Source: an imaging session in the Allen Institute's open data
# The same picture fifty times over: visual cortex in a mouse that could not wait

This mouse was meant to hold its tongue until a picture changed. Instead it licked about every three seconds for an hour, and each early lick postponed the change. The typical picture was therefore flashed 57 times in a row, and one was flashed 291 times. The animal's impatience turned a training session into an experiment on what primary visual cortex (V1) does when its input stays the same for a long time.

The cortex was far from constant. About half of its neurons shared a pause that followed each picture's disappearance. One picture excited the circuit when it first appeared and suppressed it when it was repeated. And now and then, with nothing altered on the screen, one set of neurons abruptly handed the picture over to another.

## The circuit and the experiment

Signals from the eye reach V1 through the thalamus, arrive mainly in layer 4 and pass up to layers 2 and 3. There, excitatory neurons respond to particular features in small parts of the visual field, and inhibitory neurons limit their firing. Layer 1, at the surface, holds only scattered inhibitory neurons. All these layers also receive signals about movement and arousal.

The mouse, a four-month-old male, made a fast calcium indicator (jGCaMP8s) concentrated in the cell bodies of both excitatory and inhibitory neurons, so the two kinds cannot be told apart here. The recording followed 1,591 neurons, 9.5 times a second, in eight stacked planes of a V1 column 400 µm wide. The planes ran from 43 µm deep, in layer 1, to 321 µm, probably near the top of layer 4. Response sizes below are percentage changes in a cell's fluorescence. Averages over all cells are small because they include many cells doing little. Stray light from the screen shifted the signal by up to 2% during a picture, and has been subtracted where it affects the result. Light from surrounding tissue, the neuropil, also leaks into each cell's signal. Where it matters, a second, strict figure is given with all of that light subtracted, which probably removes some real signal too.

The session belongs to the training stage at which natural photographs replace gratings. One of eight images appeared for 250 ms every 750 ms, with grey in between, and a lick just after a change of image earned water. The mouse aborted 94% of its 1,212 trials by licking early. Only 66 changes occurred, dividing the hour into 67 runs of a single image. Yet the mouse did notice changes. After three seconds without licking, it answered 80% of changes with a well-timed lick (47 of 59), against 45% of mere repeats. It mostly sat or shuffled on its wheel, and walked slowly about a fifth of the time.

## The column pauses when a picture disappears

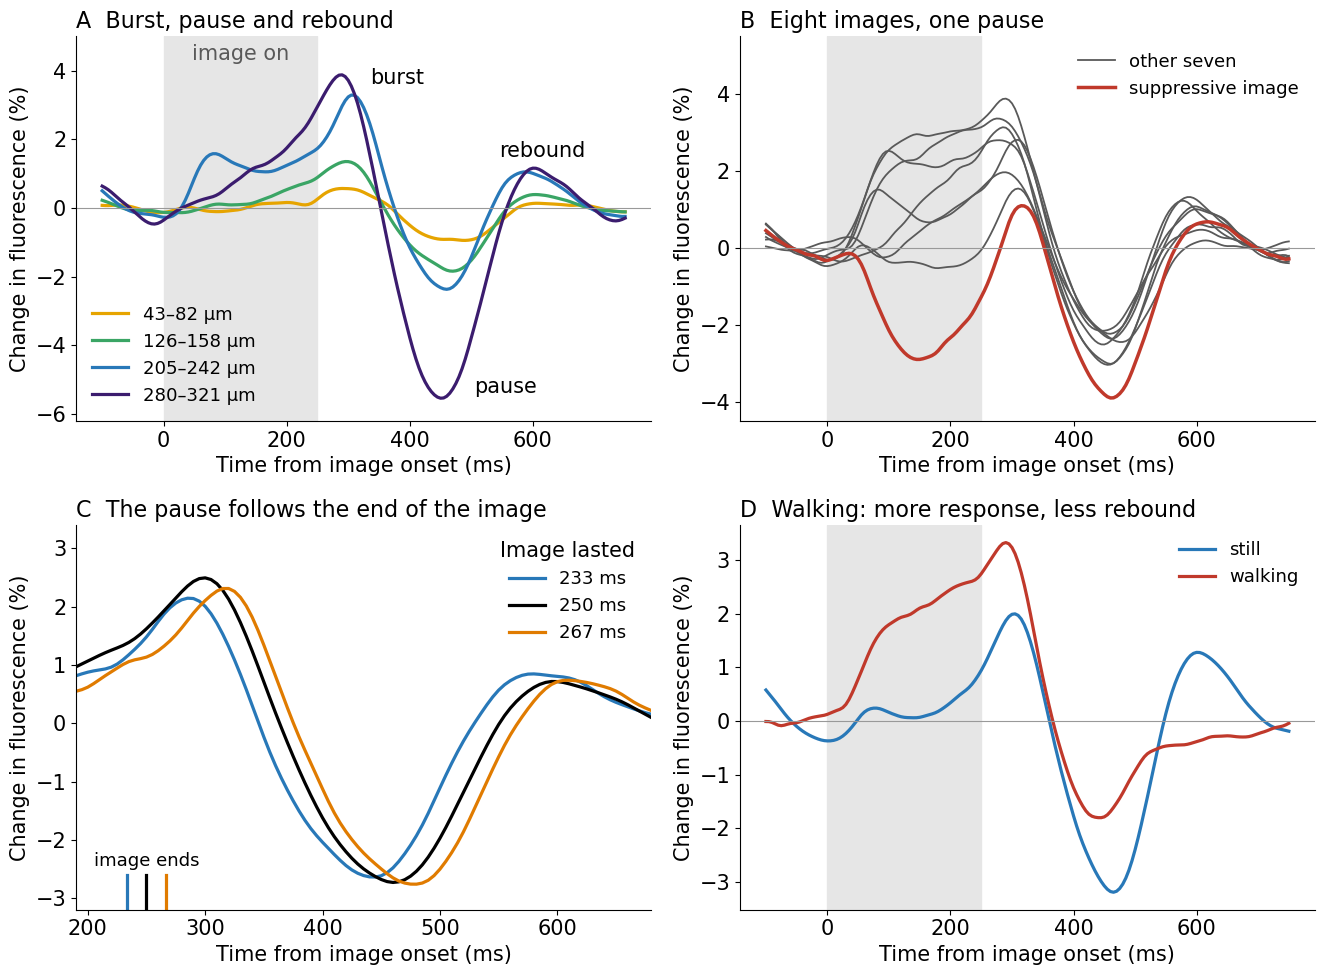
The fastest cells began to respond 40–50 ms after an image appeared. But the population as a whole peaked in a burst about 50 ms after the image had gone. Activity then fell below its starting level, reached a trough 210 ms after the image ended, and rebounded to a second peak at 350 ms, with the screen still grey (panel A). The pause lasted about 160 ms. For repeated images it was about as deep as the burst was high, and larger than the average response to the picture itself: a fall of 2.1%, against a rise of 1.2%.

The pause was present in all 67 runs and looked much the same after all eight images, however strongly they had driven the cells (panel B). It and the rebound were reliable in 55% of neurons (30% by the strict measure), while only 4% of neurons were more active at that moment than before the flash. It grew with depth, involving 25% of cells at 82 µm and 85% at 321 µm. Layer 1 broke the trend: 53% of its 45 neurons paused, although the tissue around them barely dimmed. At least some inhibitory cells, then, appear to pause along with the rest.

An accident of the display shows what sets the timing. Some flashes lasted one screen refresh less or more than intended. For images lasting 233, 250 and 267 ms, the trough came 442, 460 and 478 ms after onset (panel C). The pause tracks the end of the image almost millisecond for millisecond.

It is more than calcium fading after a response, because activity dropped below its level on a steady grey screen and then recovered unprompted. Licking does not cause it either, since it was just as deep on flashes with no lick within a second. It was weakest when the image was new. After the first flash of a run, the large response kept the signal above baseline and the rebound was small.

Burst and rebound were 300 ms apart, which would be one cycle of a rhythm near 3 Hz. Other work has found that visual stimuli set off 3–5 Hz oscillations in mouse V1 that reduce responsiveness (Einstein and colleagues, 2017), and that familiar stimuli evoke oscillations near 5 Hz (Gao, Lim and Chubykin, 2021). The pause may be one beat of such a rhythm. Its strength at depth and the participation of layer 1 suggest a brief withdrawal of excitation, perhaps from the thalamus. That is a guess, as neither the thalamus nor synaptic currents were recorded.

## Each picture recruits its own minority

In contrast to the shared pause, the response during the picture was selective, as expected in V1. A single repeated image raised fluorescence reliably by at least 5% in between 2% and 20% of neurons, depending on the image. In all, 38% of neurons responded this strongly to something (29% by the strict measure), and half of those did so to only one image. Strong responders made up 17% of the population in the upper four planes and 57% in the lower four.

The population's pattern on a single flash identified the image about 98% of the time, in runs not used to learn the patterns. Chance is 12.5%. The pause did not erase this information: accuracy was still 88% during the rebound, although lingering calcium could account for that. Selectivity of this kind is thought to arise because each neuron needs the right feature in the right place to overcome inhibition. Here it means that the mouse's early licks were not for want of a clear picture in V1.

## Repetition works on two time scales and can reverse a response

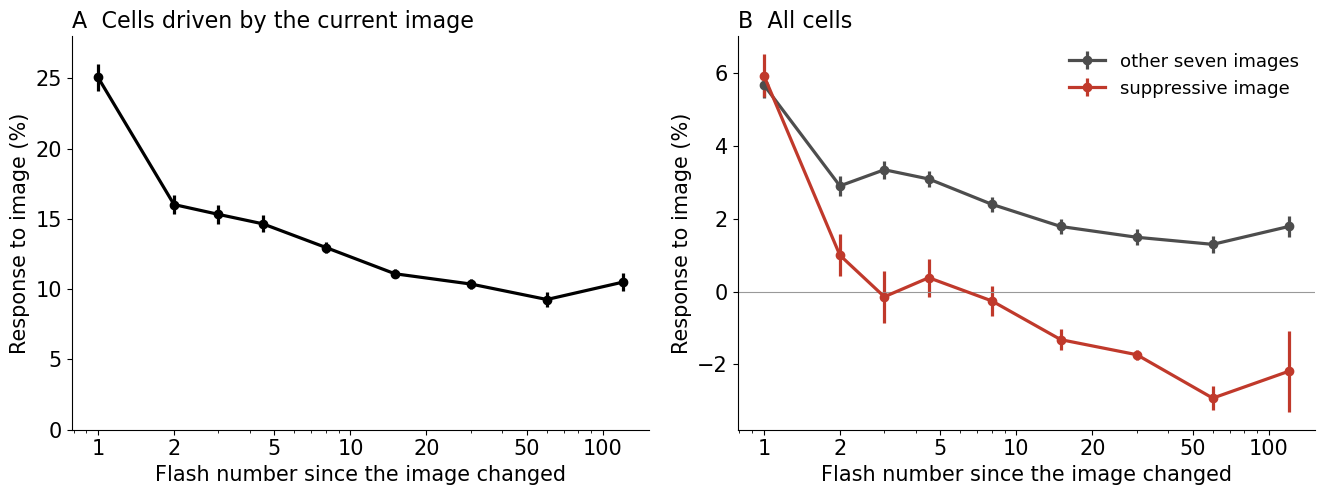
Neurons driven by an image, identified from its other runs, responded with a 25% rise to its first flash and 16% to its second (panel A). Calcium left over from the first flash exaggerates this step somewhat. A third of all neurons responded reliably more to a change than to later repeats, and almost none reliably less. Changes usually drew a lick, but that does not explain the large first response: repeats that drew a lick evoked only 11%.

The long runs revealed a second, slower decline. The response slid to 11% by flashes 11–20 and settled at about 10% after some 20 to 40 flashes, or 15 to 30 seconds. It fell between flashes 2–5 and flashes beyond the fortieth in 31 of the 33 runs that lasted at least 60 flashes. Walking and licking, including drinking the reward early in a run, accounted for roughly a third of this slow decline. It then went no further. Beyond the eightieth flash the cells kept about 40% of their first response, and the population still identified the image 96% of the time.

For one image, repetition reversed the sign of the population's response (panel B). Its first flash raised average fluorescence by about 6%, as much as the other images did. By the third flash the response was gone, after about ten it was negative, and after 40 each presentation lowered fluorescence by 2–3%. The reversal occurred in all nine runs of that image. Once repeated, it suppressed 39% of neurons and excited 5% (28% and 6% by the strict measure). The fall began about 50 ms after the image appeared, as a visual response should. It was a feature of the still mouse: during walking, the average response to this image was close to zero.

The cells that this image suppressed most tended to be those that paused most after the other images (rank correlation about 0.5). One reading is that every flash brings both selective excitation and a broad suppression. Excitation wears down with repetition, probably through synaptic depression and cellular adaptation, and for a picture whose excitation fades almost completely, suppression is what remains.

## One picture, two sets of neurons

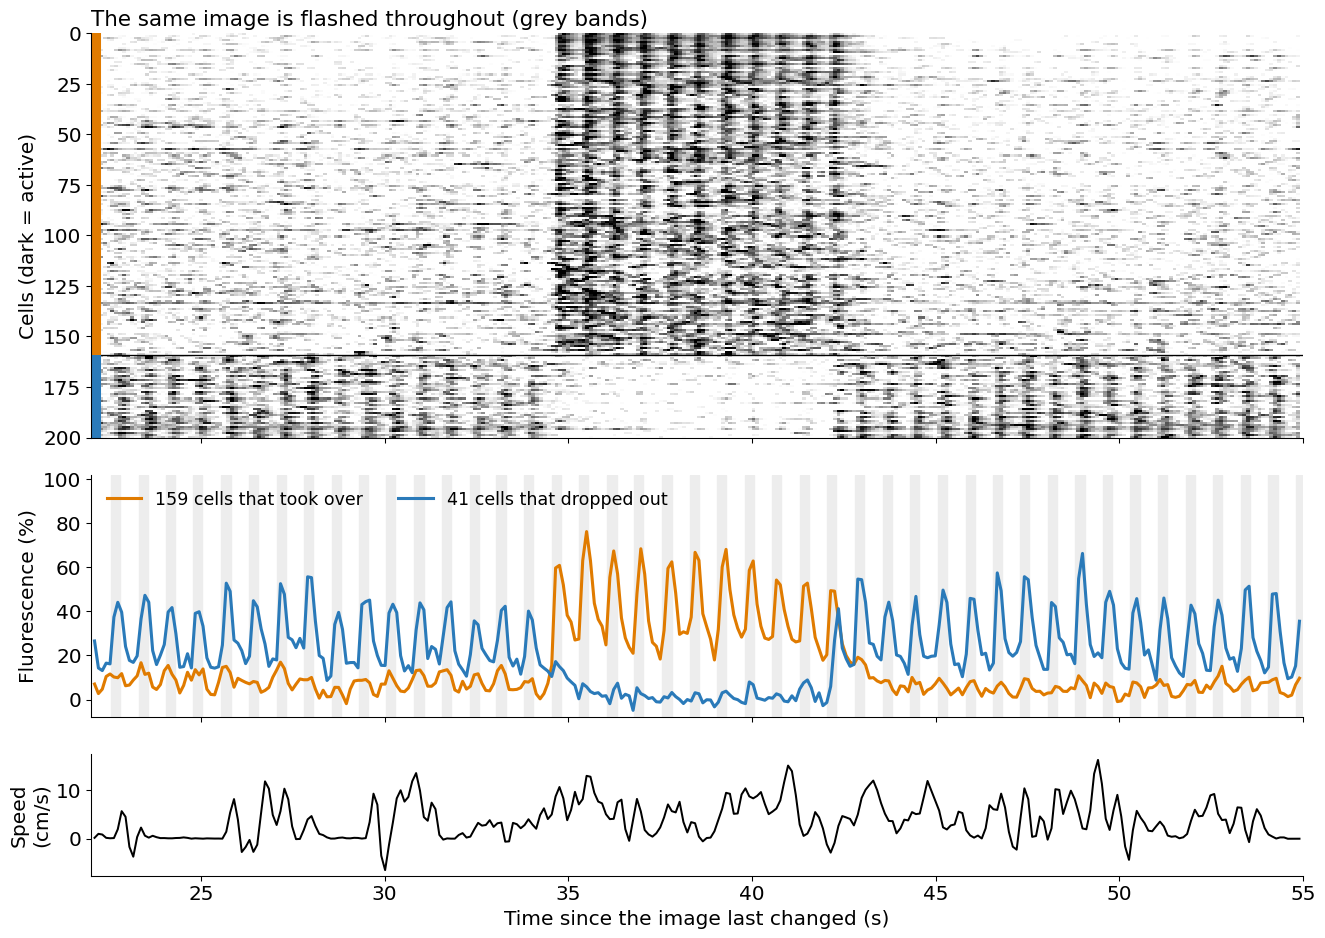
The figure shows a striking case of something unexpected. Thirty-five seconds into a run, from one flash to the next, 159 neurons that had been responding weakly raised their response from 4% to 32%. At the same moment 41 dependable responders dropped from 29% to 5%. The new arrangement held for 11 flashes, about eight seconds, and then reverted. Both sets followed the flashes, and both were spread over many planes. The same exchange recurred briefly half an hour later, during another run of the same image.

Over the hour, the population pattern made 36 large jumps in the middle of runs, although the count depends on where the line is drawn. They involved seven of the eight images but clustered in about a quarter of the runs, often in pairs a few seconds apart. Simulated activity whose fluctuations were spread evenly over the hour produced at most two. Jumps found in four of the planes also appeared in the other four. There they were 80–95% as large as the shift caused by a real change of image, and about twice the ordinary variation during walking.

Thirty of the 36 jumps came while the mouse was moving, although it moved that much on only 27% of flashes. A general rise in arousal explains them poorly, because some cells gained while others lost. A slip of the focal plane should affect the same cells whatever is on the screen. Instead, the two sets in the figure opposed each other only during their own image (correlation −0.2 in its other runs), and rose and fell together during the other seven (+0.3 to +0.6).

The likeliest cause is a movement of the eyes. Head-fixed mice make rapid eye movements together with attempted head turns (Zahler and colleagues, 2021), and a shift of gaze would put different parts of the photograph onto each neuron's receptive field. Eye position was not available, so this remains a guess, and a switch within the cortex is not excluded.

Whatever their cause, the jumps did not destroy the image's identity, which could still be read correctly on 97% of the surrounding flashes. Whether they ever fooled the mouse is unclear. It began licking within 1.5 seconds of 16 jumps, where its habits predicted 15, but the sample is small and most jumps came soon after a lick, when it was least likely to lick again.

## Walking divides the column

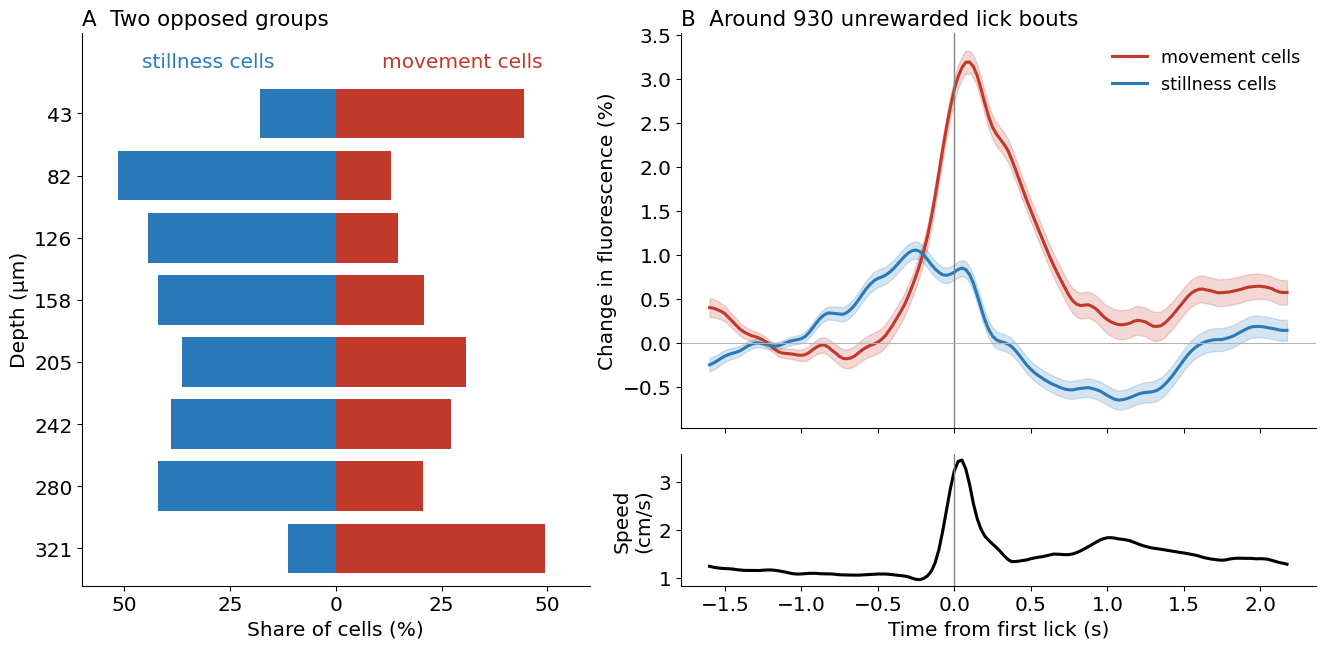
Walking is known to strengthen visual responses in V1, and it did so here, from an average of 0.6% in the still mouse to 2.2%. It had the opposite effect on the rebound after the pause, which shrank from 3.7% to 1.4%, measured from the trough (first figure, panel D). Both differences held on flashes free of licking. The still cortex mainly rang after the picture, and the moving cortex mainly responded during it.

Activity just before each flash hardly rose with walking, because two groups of neurons pulled in opposite directions. A quarter of the cells, here called movement cells, became more active. Another 38% became less active and are here called stillness cells. Inferred firing rose about 2.5-fold in the typical movement cell and halved in the typical stillness cell. Each cell's preference was stable between the two halves of the hour (correlation 0.91) and survived strict removal of neuropil light, although the two groups were then equal in size, at 28% each.

The balance depended on depth (panel A above). From 82 to 280 µm, stillness cells outnumbered movement cells by 42% to 22% (only 31% to 25% by the strict measure). The order was reversed at both ends of the column: movement cells led by 44% to 18% in layer 1, and by 49% to 11% at 321 µm. Each end is represented by only one plane. Several classes of inhibitory neuron are known to become more active during locomotion (Pakan and colleagues, 2016). A plausible arrangement is that movement boosts both the input arriving from below and the inhibition coming from above, so that many neurons in between lose background activity while their responses to pictures grow.

## The cortex cycles with the impatient licks

The mouse's unrewarded licks were mostly one or two flicks of the tongue, accompanied by a small jerk of the wheel. Apart from any response to the flashes, 58% of neurons became more active around these licks (34% by the strict measure), including 41 of the 45 in layer 1 (18 by the strict measure). Small movements of the brain with each lick may contribute.

The two groups took turns (panel B above). Stillness cells began to climb about a second before the lick and peaked 250 ms before it, just ahead of the wheel's movement. Movement cells rose later and more steeply, peaking 100 ms after the tongue touched the spout. Stillness cells then sank to a minimum about a second after the lick and began to climb again. With a lick bout every 2.8 seconds, V1 went through this cycle over and over. Its average swing, about 2%, was as large as the average response to a repeated picture or larger.

The early climb resembles a growing urge to lick, but the evidence for that is weak. Activity just before a flash distinguished flashes followed by a lick from the rest with a score of only 0.57, where 0.5 is chance and 1 is perfect. The mouse's recent behaviour, including the time since its last lick, scored 0.63, and adding the neurons raised that to just 0.65. More probably, each movement suppresses the stillness cells, and they recover until the next one. Time since the last lick and the stillness of the wheel accounted for about 60% of the climb.

## Neighbours, quiet cells and the blank screen

Position within the column said almost nothing about which pictures a neuron preferred. By the strict measure, the preferences of selective cells in different planes correlated at 0.12 whether they lay 20–50 µm or 200–300 µm apart sideways. Vertical separation mattered as little. Moment-to-moment fluctuations were slightly more local, with correlations falling from 0.025 to 0.018 over the same distances. This fits the known intermingling of preferences in rodent V1.

Few neurons were indifferent to everything. About 40% were not reliably excited by any repeated image, but most of those took part in the pause, and 88% followed walking or licking. By the strict measure, 15% of all cells showed no detectable visual influence. They were concentrated near the top of layer 2, making up half the cells at 82 µm and 1% at 321 µm, and most of them still followed behaviour. Dimness explains part of this, since among the brighter cells at 82 µm the share was about 30%.

The screen was blank for about 20 seconds before the task and 20 seconds after it. Average activity then (3.6% and 2.7% above the cells' resting fluorescence) was about the same as during the task (3.4%). Pairs of cells that fluctuated together on the blank screen tended to do so during the task as well (correlation 0.22 across pairs), but had hardly any tendency to prefer the same pictures (0.03). These short samples suggest that spontaneous activity reflects shared state more than shared tuning. They also suggest that a stream of repeated pictures adds little to the total activity of this circuit. It mainly changes which neurons are active, and when.

All of this comes from one column in one mouse on one day. It cannot show whether the pause, or the cycle around each lick, changes as the animal learns to wait.

